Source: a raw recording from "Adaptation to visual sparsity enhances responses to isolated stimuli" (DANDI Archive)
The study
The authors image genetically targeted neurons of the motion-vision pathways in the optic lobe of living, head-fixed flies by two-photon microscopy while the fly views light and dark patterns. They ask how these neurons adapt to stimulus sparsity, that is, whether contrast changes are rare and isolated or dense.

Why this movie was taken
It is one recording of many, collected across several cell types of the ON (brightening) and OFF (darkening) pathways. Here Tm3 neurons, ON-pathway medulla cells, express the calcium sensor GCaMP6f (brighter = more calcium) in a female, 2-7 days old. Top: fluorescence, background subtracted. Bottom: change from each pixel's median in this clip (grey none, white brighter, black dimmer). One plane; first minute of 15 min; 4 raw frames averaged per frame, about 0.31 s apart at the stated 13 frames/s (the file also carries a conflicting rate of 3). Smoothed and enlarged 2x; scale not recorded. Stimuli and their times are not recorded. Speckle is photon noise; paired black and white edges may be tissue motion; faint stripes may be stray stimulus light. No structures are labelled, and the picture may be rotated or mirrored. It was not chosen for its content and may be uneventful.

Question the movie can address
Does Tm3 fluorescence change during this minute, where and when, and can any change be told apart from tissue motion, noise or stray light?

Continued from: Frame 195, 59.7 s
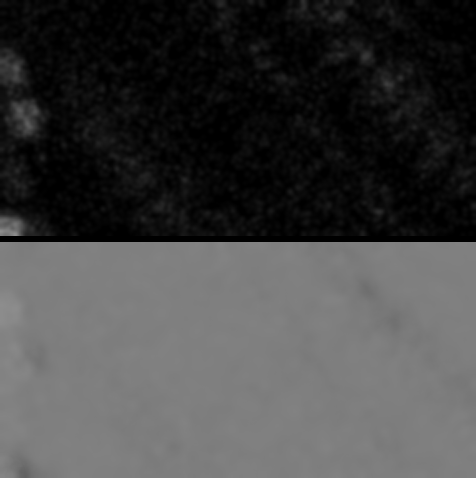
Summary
Tm3 neurons relay brightening from lamina to the motion circuit. Light hyperpolarizes L1, glutamatergic inhibition of Tm3 lifts, and calcium enters its arbors. Here the arbors form two main bands and a fainter middle strand joined by thin fibres. Tm3 dendrites lie in medulla layers M1 and M5 and outputs in M9/10 (PMC6845231), so the near band beside the probable somata, the middle strand and the far band probably correspond to these in order.

The cells began near rest (0.0 s), with a small rise passing along the far band to about 2.2 s. Seven near-synchronous transients followed, 2.0 s apart from 4.3 to 16.9 s, each 0.8-1 s wide. Silence followed from about 18.5 to 23.4 s. Later responses were more local or ordered along the columns: about 23.7-28.5, 36.6-42.5, 46.2-49.2 and 52.6-57.8 s. Between them the arbors returned to the same low floor, still present at 59.7 s.

Probable somata stayed bright longer than arbors after each burst. The pattern fits widespread periodic ON drive, then moving or patterned ON drive.

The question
Tm3 fluorescence clearly changes, most strongly in the far band, with the middle strand, near band and crossing fibres; 4.3, 7.4, 27.7, 40.3, 47.1 and 56.0 s show this well against rest at 0.0 and 59.7 s. Gains of several-fold in separate layers and changing column order argue for calcium over noise, stray light or motion alone. Dark gaps add little, because background was subtracted. A second fly's Tm3 cells, recorded from the start of their session, show the same seven transients, silences and later bursts at nearly the same times (correlation 0.88), so the activity is very probably visually driven.

Motion is real, however. The bright body drifts sideways over the minute, a rounded profile absent early appears from 26.5 s, and fibre patterns change, so depth probably shifted. Changes in the probable somata remain ambiguous. Without stimulus records, adaptation to sparsity cannot be judged.

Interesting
1. Column order changes between bursts. Columns away from the rounded profiles led at about 40 s (a 0.7 s sweep) and at 55-56.5 s (1.3 s), but lagged at 47 s, in two layers. A moving ON edge changing direction and speed could explain this; fixed delays could not. Confidence is moderate to high. Aligning responses to stimulus records and mapping each column's receptive field would test it.

2. Probable somata rise with their columns but empty about two to three times more slowly, usually with time constants of 1.2-2.2 s against 0.6-0.9 s in arbors. Low surface-to-volume ratio or weaker extrusion could slow clearance, so somatic recordings may blur fast stimuli. Confidence is moderate because drift overlaps. Volumetric imaging with a calcium-insensitive red marker would separate them.

3. Near-band peaks fell by almost half over the seven transients, while far-band peaks fell by about a tenth. Layer-specific adaptation is possible, but one end of the middle strand did not weaken and the edge structure grew, so a tilted focus drift is likelier. The near band's lag in sweeps probably reflects which columns it samples, since it rises with the far band when all columns respond together. Confidence is low. Sparse labelling of single Tm3 cells across layers, with a red reference, would decide.

